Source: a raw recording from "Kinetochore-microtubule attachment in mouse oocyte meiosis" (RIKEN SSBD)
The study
The authors ask how the stability of kinetochore-microtubule attachments is regulated in space and time during meiosis I in mouse oocytes, considering Aurora B/C kinase, PP2A-B56 phosphatase and the stretching of bivalents (paired homologous chromosomes).

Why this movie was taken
It is one of a set of oocytes expressing 3mEGFP-PP2A-B56ε (by the folder name), with or without monastrol, an inhibitor of the spindle motor kinesin-5. The name contains 'monastrol', but this oocyte's condition is not recorded. Left: confocal fluorescence, a maximum projection of 25 planes 1 µm apart, so depth is lost; green is the fusion, magenta is unnamed and marks chromosomes or kinetochores. Right: transmitted light, middle plane only. 0.068 µm per pixel, 30 µm field. 45 frames, about 15.1 min apart, 0 to 662.7 min; stage at the first frame and drug timing are not recorded. Ten frames are missing and black. Whole-field jumps are probably re-centring. Contrast is fixed per channel for this movie, so weak signal may be mostly background; bleaching is uncorrected.

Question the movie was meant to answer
Where is PP2A-B56ε found during meiosis, does its level at kinetochores change with time, and does bivalent stretching matter?

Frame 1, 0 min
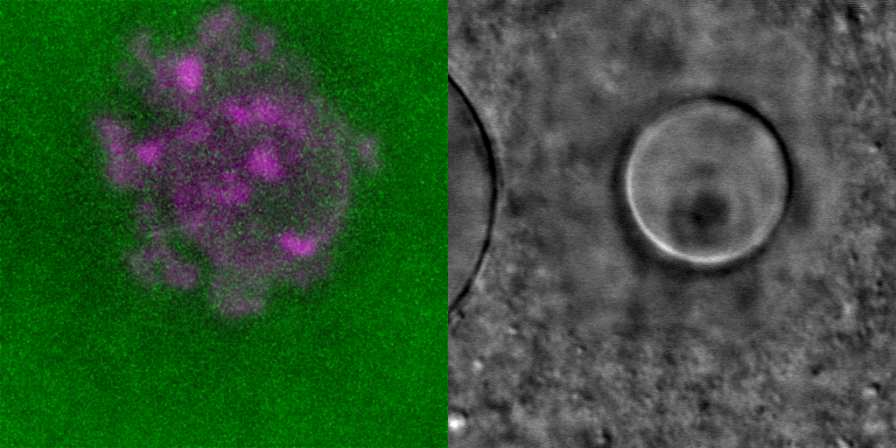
This is a mouse oocyte at the start of meiosis I, before any spindle is evident. In a normal division, the nucleus (germinal vesicle) breaks down, its bivalents condense, and a spindle without centrosomes forms and gradually becomes bipolar. Microtubules then pull homologous kinetochores toward opposite poles, stretching each bivalent. From other work, Aurora B/C destabilises attachments by phosphorylating kinetochore proteins, and PP2A-B56 opposes it. The experiment follows 3mEGFP-PP2A-B56ε to ask whether the phosphatase accumulates at kinetochores over time. Blocking kinesin-5 with monastrol prevents poles from separating and reduces stretch, but whether this cell received it is unknown.

The chromatin still looks like prophase: the second marker coats a smooth sphere about 11 µm wide and forms clumps on and around it, with no separate bivalents. That sphere matches the round body in transmitted light, so it is probably the nucleolus, with a vacuole inside; brighter clumps may be clustered pericentromeric heterochromatin. A granule-poor zone around it fits nucleoplasm, although its envelope is barely resolved. PP2A-B56ε is diffuse and weaker across this whole nuclear zone, most of all over the nucleolus and chromatin, so the envelope is probably still intact and keeping the fusion out. It shows no kinetochore-like foci. The larger smooth body nearby is possibly an oil droplet from microinjection.

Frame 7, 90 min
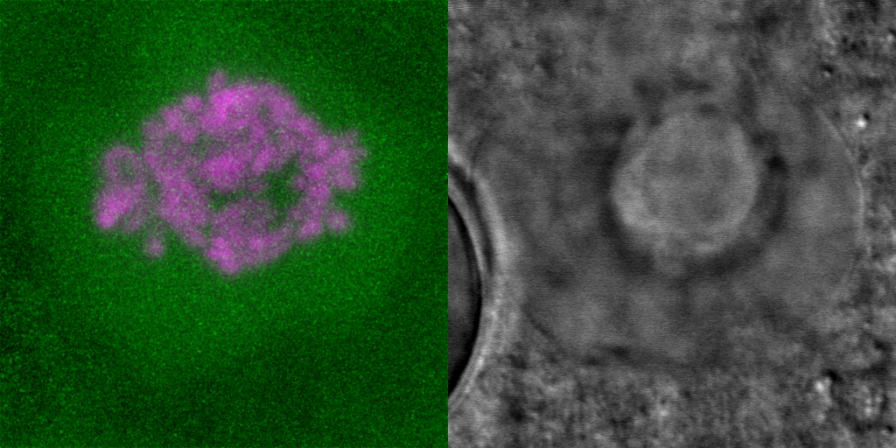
The oocyte is probably entering germinal vesicle breakdown: between 75 and 90 min the nucleolus loses its sharp, round edge and becomes blurred and uneven, while the chromatin draws into thicker, more distinct bodies around it. In other mouse oocytes, CDK1 activation drives chromosome condensation, nucleolar disassembly and envelope breakdown close together. Condensation begins more gradually here, with denser chromatin already at 60 and 75 min, whereas the nucleolus changes within one interval. Individual bivalents are still not resolved.

The nucleus keeps a thin outline about 26 µm across from 15 to 75 min, and parts of it persist at 90 min, so the envelope may be permeable but not yet dispersed.

PP2A-B56ε reverses its distribution over the same interval. At 75 min it is still depleted from the nuclear region; at 90 min it is about 1.6 times brighter there than in the surrounding cytoplasm. It may be entering through a leaky envelope into organelle-poor space, though regulated import is possible. No kinetochore-like foci are evident.

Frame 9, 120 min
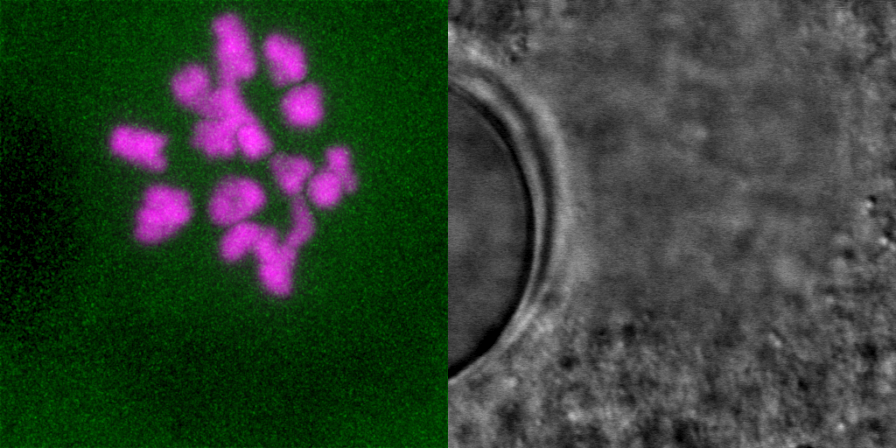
The oocyte has completed germinal vesicle breakdown and entered early prometaphase I. By 120 min the nucleolus and nuclear outline are gone, and the chromatin has resolved into about a dozen or more compact bodies, some touching or overlapping in projection. These are probably the bivalents, of which a mouse oocyte has 20. Condensin-driven compaction under CDK1 probably explains why the chromatin label is now brighter and sharply bounded. Because it fills whole bodies, the second marker reports chromatin rather than kinetochores.

The bivalents are scattered over roughly 16 by 19 µm without a plate or common axis, so there is no sign yet of organised bipolar pulling. It is too early to infer whether kinesin-5 is blocked.

PP2A-B56ε has lost its sharp nuclear border and dimmed, but it still forms a broad haze around the bivalents, roughly one and a half times as bright as cytoplasm farther out. It is therefore spreading out rather than already mixed, as expected once the envelope has gone. It forms no clear foci on the bivalents, so any kinetochore recruitment is still below detection.

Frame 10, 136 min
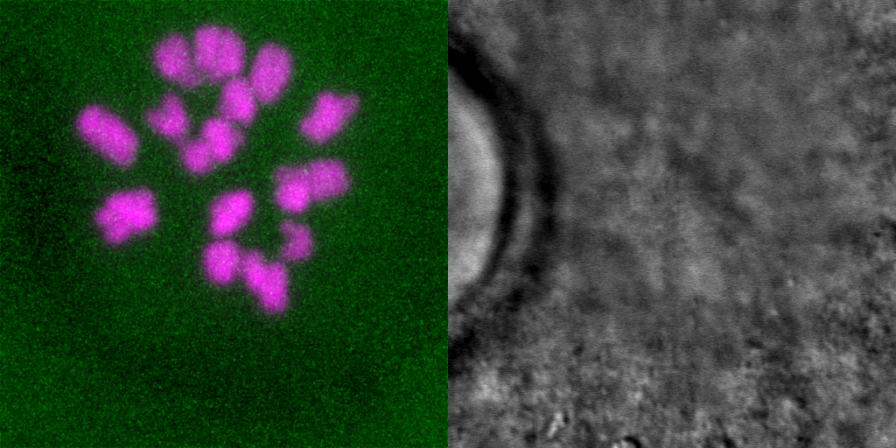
The bivalents are individualising further in early prometaphase I. About 16 or 17 bodies can now be distinguished, mostly short, rounded ovals. The thin chromatin strand that linked neighbours at 120 min has gone, leaving a compact, curved body in its place. Continued condensin compaction and topoisomerase II untangling would probably produce this, though rotation in depth could also separate bodies that overlapped in projection.

The group has not gathered: its narrower dimension widened from about 16 to 19 µm, and the long axes of the bivalents point in different directions. In other mouse oocytes, microtubules assemble around chromosomes at this stage and can push them outward before a bipolar spindle forms, which may contribute here, but microtubules are unlabelled. Nothing shows organised stretching, and a scattered group is normal this early with or without monastrol.

PP2A-B56ε remains mostly diffuse in the cytoplasm. Faint specks over some bivalents are too close to the noise to count as kinetochore recruitment.

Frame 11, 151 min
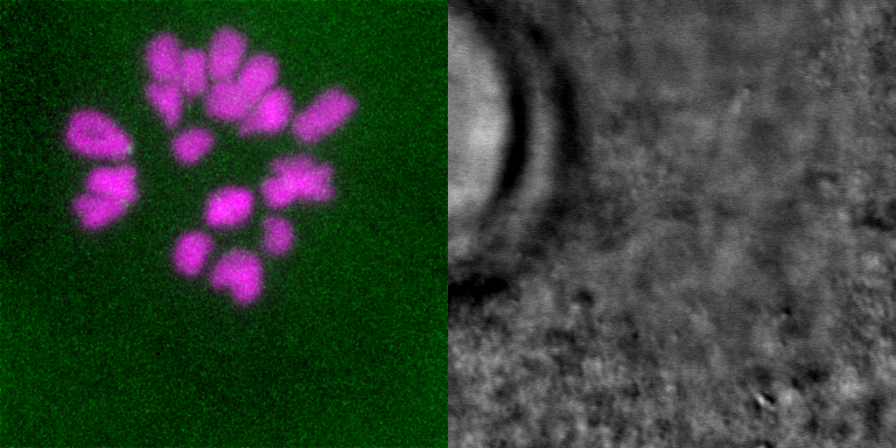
The bivalents are reshuffling within the prometaphase I group without yet aligning. Several change position and orientation relative to their neighbours, some by roughly 2 µm, while the group still spans about 19 µm. Motor-driven sliding along forming microtubules would probably do this, though the microtubules are unlabelled and 15-min gaps prevent confident tracking of every bivalent. Many bivalents now lie toward the periphery, but at least two remain inside, so this is not a clear belt or plate.

One outer bivalent now looks like a broad oval with a dim centre. It may have rotated to show a loop, as expected if two chiasmata hold the homologues together. A faint PP2A-B56ε spot sits at its inward-facing tip. Mouse centromeres lie near chromosome ends, so this could be early kinetochore recruitment, but one spot in one frame is weak evidence. Most bivalents lack clear foci, and none is convincingly stretched. The treatment remains undetermined.

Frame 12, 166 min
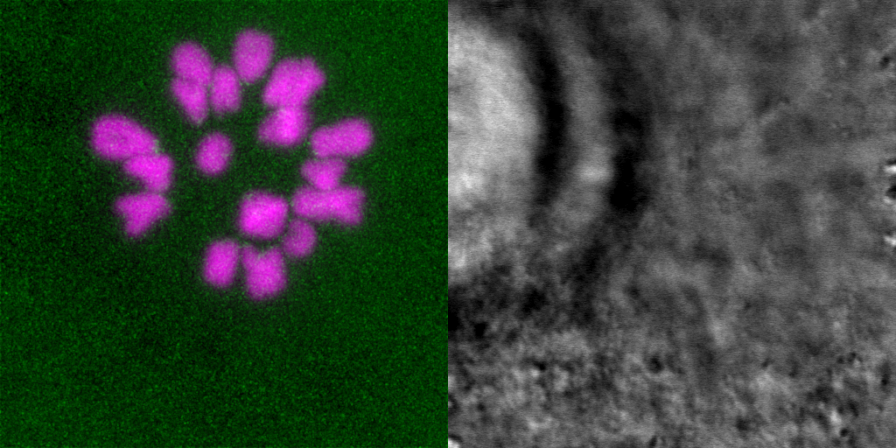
The bivalents are still rearranging locally in prometaphase I, without gathering onto a plate. After allowing for the drift shared by the whole group, most keep their places, but a few move by about 1-1.5 µm: two that were pressed together beside the broad oval bivalent have parted, one moving against the oval. Most now lie around a sparsely occupied centre, with at least two still inside. In other oocytes, bivalents can ride on the surface of a microtubule ball and form a belt before full bipolarity. A monopolar array could give a similar ring, so this does not reveal whether kinesin-5 is blocked.

The faint PP2A-B56ε spot persists at the inward tip of the broad oval, and another weak patch lies in the notch of a bivalent at the group's edge. Persistence at a chromosome end strengthens the case for early kinetochore recruitment, although most bivalents lack clear foci. None looks convincingly stretched, so this faint signal may not require strong stretching.

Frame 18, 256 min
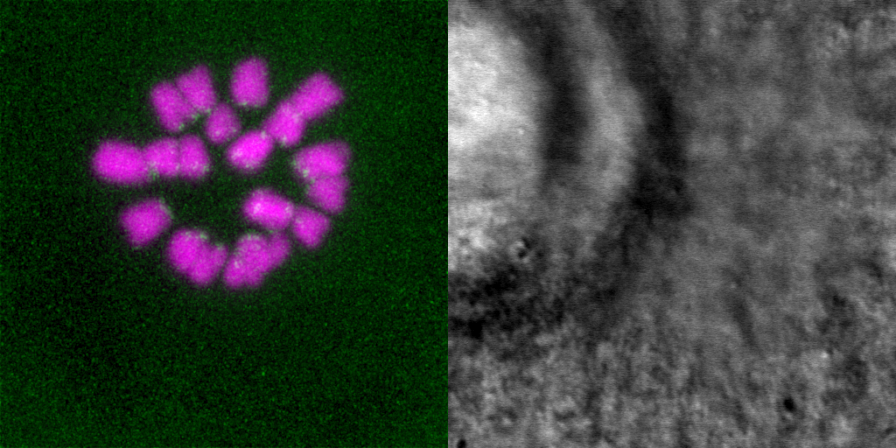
PP2A-B56ε is now accumulating at probable kinetochores. Weak specks at several chromosome ends at 196 min become clearer foci by 211 min, and by 256 min most bivalents carry them, often in pairs or short rows. The surrounding cytoplasm dims over the same time, so neither bleaching nor a general brightening can produce this gain. In mouse oocytes, PP2A-B56 is brought to the outer kinetochore by BubR1 and to the inner centromere by Sgo2 (PMC12357305); in human cells B56ε is mostly at the centromere (PMC6398977). These foci could include both pools.

The bivalents have also oriented. The group had already contracted from about 19 by 18 µm to 17 by 16 µm by 196 min, and it is 17 by 15 µm now. Many bivalents point radially, with foci mostly on the ends facing the sparse centre: the foci lie about 4.5 µm from it, the chromatin about 6 µm. Several appear to present both homologues' kinetochores inward, as expected if they are pulled toward one central pole. That would fit a monopolar, kinesin-5-blocked spindle, but bivalents on an apolar microtubule ball also form a belt before bipolarity (PMC12457643), and seen along its axis this could look similar. Microtubules are unlabelled, so the two cannot yet be told apart.

The bivalents remain compact, without clear pole-to-pole stretching, so recruitment evidently begins without strong stretch; whether stretch would boost it cannot be judged here.

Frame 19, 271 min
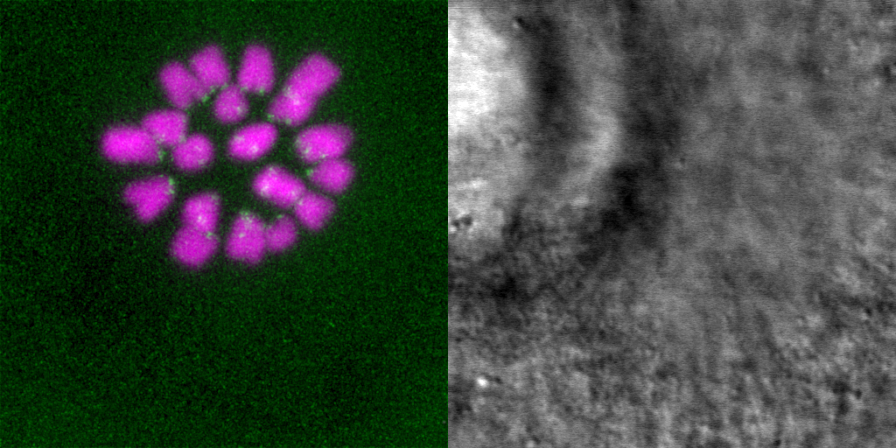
The bivalents are keeping their inward-facing arrangement in prometaphase I while shifting locally. The group still spans about 17 by 15 µm, so the earlier contraction has paused. Crowded bivalents have separated: two in the former row of three have moved apart, one now appearing rounded and probably tilted toward end-on, a compact cluster at the lower left has opened into two lobes, and an overlapping pair at the opposite edge has rearranged. This suggests continuing forces on individual bivalents rather than gathering onto a plate.

PP2A-B56ε foci are still strengthening, by about a fifth over this interval, and several now stand out at or just beyond the inward chromatin edge. Some outer bivalents carry two foci side by side on their inward ends. If these mark the two homologues, both are facing one centre. A single pole would do this; in a mature bipolar belt viewed along its axis, they should face opposite ways in depth. An apolar microtubule ball, before the poles separate, could still give the same picture. Paired sister kinetochores remain possible, and two brighter inner bivalents do not show this clearly. No bivalent shows new stretching, so the phosphatase accumulates without obvious strong tension.

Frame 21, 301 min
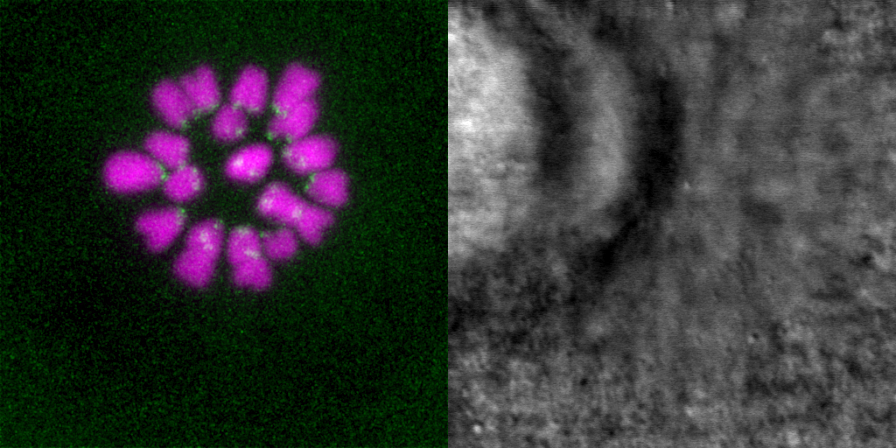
The bivalents are holding their rosette in prometaphase I, still about 16.5 by 15 µm, while individuals slide past one another. On the upper flank, two bivalents that overlapped end to end shifted apart by 286 min, the inner one moving about 1-2 µm, and partly overlap again by 301 min. Another, at the lower edge, has resolved into two lobes. Its PP2A-B56ε foci sit at the inner tip and the waist, with none clear at the outer end, as expected for two overlapping bivalents rather than one stretched between poles. Counting such lobes separately gives close to the expected 20.

PP2A-B56ε stays at inward-facing ends, with clear paired foci on several bivalents and only a small gain, if any. Persistence of this inward orientation, without a plate forming, further favours a monopolar, kinesin-5-inhibited spindle, although depth is lost and treatment is unrecorded. On that reading, the phosphatase stays at kinetochores without strong bivalent stretch, though microtubule pulling could still create some tension.

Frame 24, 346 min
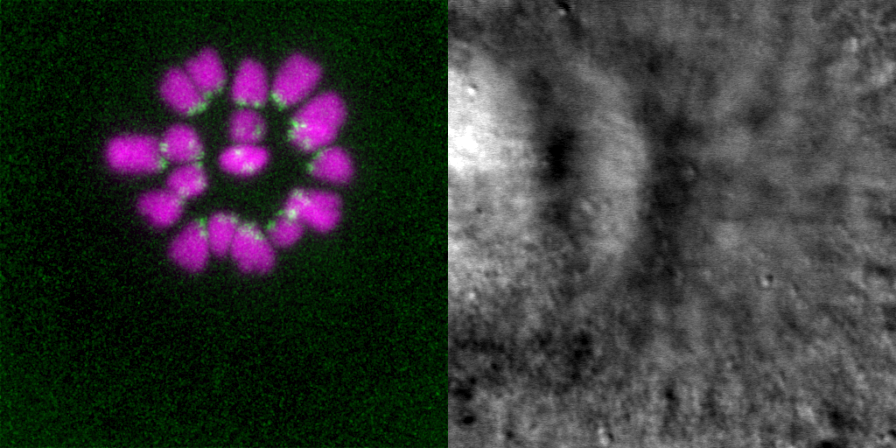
The rosette is becoming a cleaner single-tier ring, with kinetochores facing a common, emptier centre. Its overall size is unchanged at about 17 by 15 µm. Several bivalents that lay inside or across others have slid sideways or outward: one pair at the lower edge now sits nearly side by side, showing it was two bivalents rather than one stretched between poles. Motors and microtubules would probably produce this by holding the bivalents at similar distances from a central pole.

Transmitted light gives independent support: the granular cytoplasm around the chromosomes is drawn into faint streaks that point toward the group, as organelles would be if they lay along microtubules spreading from one centre. The microtubules themselves are not seen.

PP2A-B56ε foci now stand out on most inward ends, about a quarter brighter than at 301 min although the cytoplasm has not brightened. Several bivalents, including one at the top, carry separate clusters at both inner corners, as expected if both homologues face the same pole. Two bivalents remain over the centre; the brighter carries two foci within its outline and may be seen end-on.

Nearly four hours after nuclear breakdown there is no plate, which further supports a kinesin-5-blocked, monopolar spindle. PP2A-B56ε thus keeps accumulating without obvious bivalent stretching.

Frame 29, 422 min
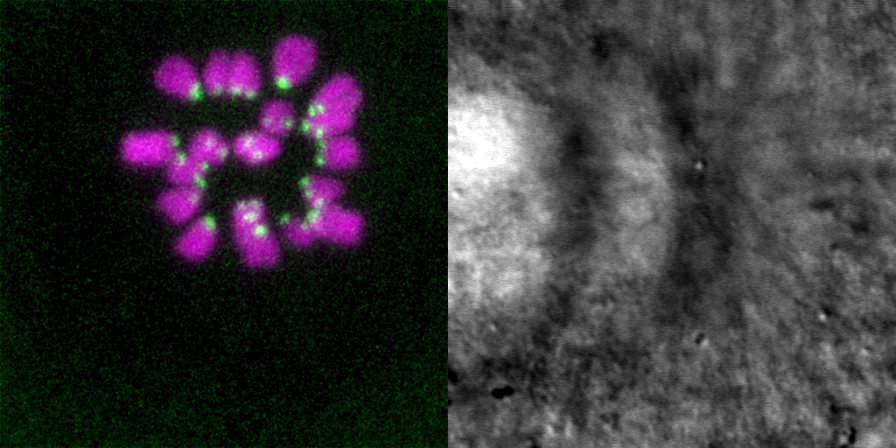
PP2A-B56ε is still building up at kinetochores although the bivalents remain unstretched. Foci on inward ends are about 40% brighter than at 346 min; the gain is gradual and already clear at 361 min. The same focus followed on one bivalent of the upper row nearly doubles, and the surrounding cytoplasm dims meanwhile, so this is probably net recruitment rather than clustering of neighbouring kinetochores. CDK1 activity rises gradually through prometaphase I in mouse oocytes (PMC12214816), and CDK1 and Plk1 phosphorylation strengthens the binding of BubR1 to B56 (PMC12357305), so this might drive it.

Several foci sit just beyond the chromatin edge, often paired at a bivalent's inner corners, suggesting that kinetochores of both homologues are pulled toward the same centre. Some local tension is therefore possible.

The group still spans about 16 µm, but its tidy ring has become angular as bivalents slide past one another. At the lower edge, two neighbours now overlap end to end, mimicking one long bivalent.

About five hours after nuclear breakdown, the absence of a plate, with cytoplasmic granules still streaked toward the group, further supports kinesin-5 inhibition. On that reading, PP2A-B56ε rises with time without strong bipolar stretching, though stretching could still enhance it.

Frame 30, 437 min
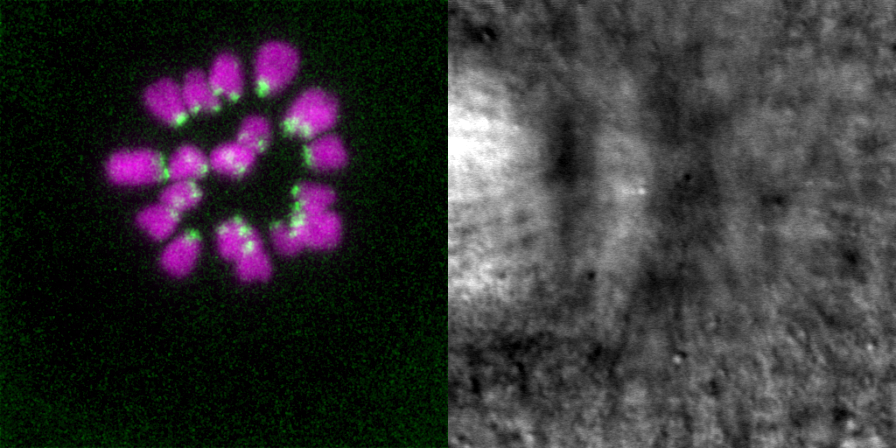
The bivalents are still jostling around a common centre in prometaphase I, with no move toward a plate. The group remains about 16 µm across, and after allowing for its shared drift most bivalents shift by only about 1 µm. At the lower edge, the two that overlapped end to end have splayed apart. In the upper row, one slid outward past its neighbour, and each now shows a PP2A-B56ε focus at both inner corners. This again fits both homologues facing one pole, as expected if kinesin-5 is blocked.

On the upper flank, two overlapping bivalents now look like one compact body, their spread foci gathered into two clusters. One probably swung behind the other, which would help explain why only about 18 bodies are countable.

PP2A-B56ε stays on inward ends without a clear further gain over this interval; the tighter clusters probably reflect overlap rather than recruitment. The bivalents still show no new stretching, so the phosphatase persists without it.

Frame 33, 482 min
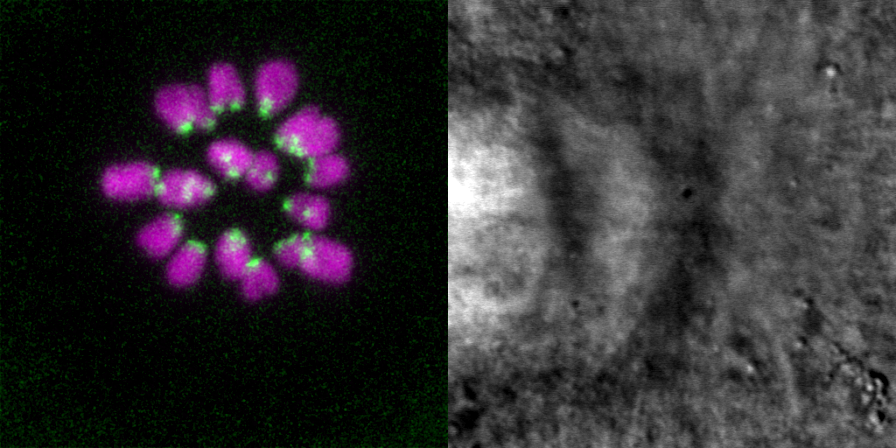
The bivalents keep sliding past one another in prometaphase I while their PP2A-B56ε-marked ends stay turned toward the shared centre. The three heaped at the lower right had splayed apart by 452 min. By 482 min one stands alone and the other two overlap again. The lower-edge pair also separated: the outer bivalent's focus sat only at its inward tip, the inner one's on its own centre-facing end. This is the same inward polarity on each, not one bivalent stretched between poles.

On the upper flank, the compact body is now broader and notched, supporting my earlier reading of two bivalents. One of the left-flank pair has probably slid inward over its neighbour, though the longer gap makes this uncertain.

The group still spans about 16-17 µm without a plate, roughly six hours after nuclear breakdown, as expected if opposing poles cannot separate. PP2A-B56ε foci persist with no clear further gain, so its kinetochore level may be plateauing without evident bipolar stretch.

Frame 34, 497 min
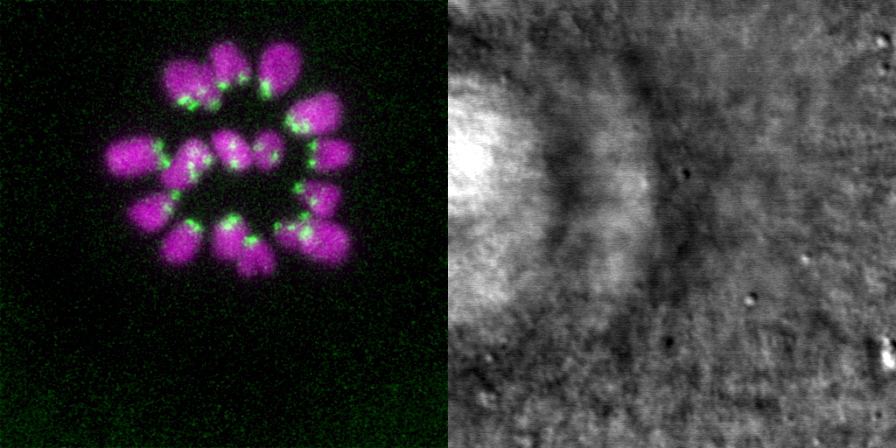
The bivalents are still sliding around a shared centre in prometaphase I, about 16.5 by 16 µm across, with no plate forming. The clearest move is on the left flank, where one bivalent had probably slid over its neighbour. That overlapped body has opened out at an angle from the outer bivalent, as expected of two bivalents beginning to slide apart, and most of its PP2A-B56ε foci now lie along its centre-facing side. Uneven microtubule pulling on their kinetochores could move them this way.

Over the centre, the two touching bivalents have moved about 1 µm relative to each other. The smaller now shows foci on opposite sides of a rounded outline, as expected if its kinetochore end is viewed nearly end-on, so this need not be pole-to-pole stretching. The notched body on the upper flank has narrowed again, probably as its two bivalents realigned in depth.

PP2A-B56ε foci are about a tenth brighter, a small step that a shift in depth could explain, so the steep rise is over. The phosphatase remains on kinetochores while the bivalents stay compact, as expected with kinesin-5 blocked, although the treatment is still inferred.

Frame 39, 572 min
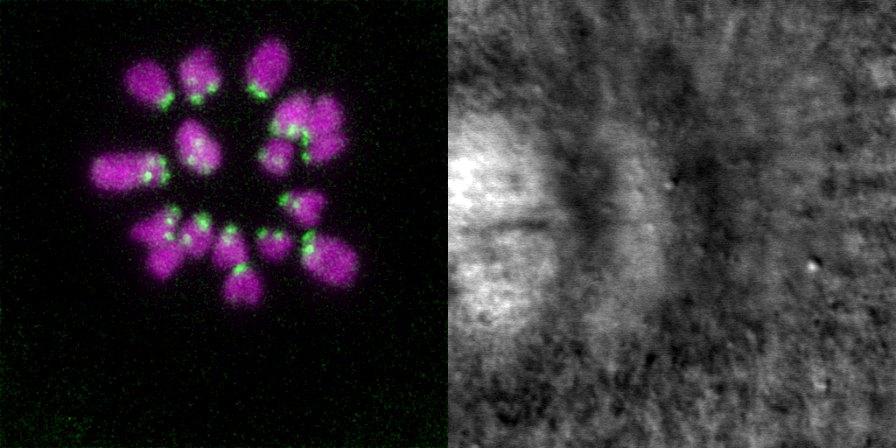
The rosette is loosening: bivalents are spreading outward while their kinetochores still face the common centre. The group widens from about 16.5 by 16 µm to 18 by 18 µm, mostly between 527 and 557 min. Growing microtubules or chromokinesins pushing on the arms could drive this, although some of it may be tilt or flattening in depth.

Spreading also unpicks overlaps. On the left flank, the overlapped pair resolved into two parts by 512 min; one then joined the outer neighbour and the other merged with the central bivalent. The smaller central bivalent left the middle and came to rest against the upper-right group by 557 min, so a single bright body remains over the centre. Single-looking bodies at the lower edge and upper right also became two, bringing the count to about 19-20.

PP2A-B56ε stays on inward ends at a nearly steady level from 497 to 572 min, so its accumulation has reached a plateau. About 7.5 hours after nuclear breakdown, there is still neither plate nor homologue separation, consistent with kinesin-5 inhibition and probably a checkpoint delay.

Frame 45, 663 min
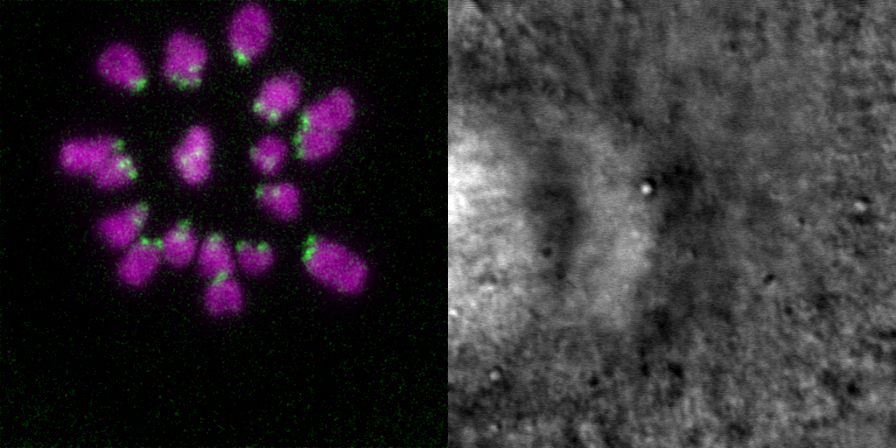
The rosette is expanding further in prometaphase I, as though the central array holds the bivalents at greater distances while their kinetochores stay turned toward it. The group grows from about 18 by 18 µm to 21 by 21 µm, and the PP2A-B56ε foci move outward with the chromatin, from about 5.3 to 6 µm from the centre. The steps are uneven: the large bivalent at the lower right shifts outward between 602 and 618 min, and the tightly packed upper-right trio has parted by 648 min, leaving one bivalent alone beside a pair. Longer microtubules or chromokinesin pushing on the arms could do this, although flattening in depth may contribute.

PP2A-B56ε still sits at the inward ends, including on the bivalents that moved outward, but its foci have dimmed by about a fifth since 602 min, more than the chromatin label has. This may be partial loss from kinetochores, although bleaching or depth could also explain it.

About nine hours after nuclear breakdown, some 18-20 bodies remain, with no plate or homologue separation, which is consistent with monopolar, kinesin-5-inhibited arrest; two other oocytes of this set separated their homologues about 5.5 and 6.5 hours after breakdown. On that inferred treatment, PP2A-B56ε accumulated over hours without bipolar stretching; whether stretching adds more needs a matched bipolar control.

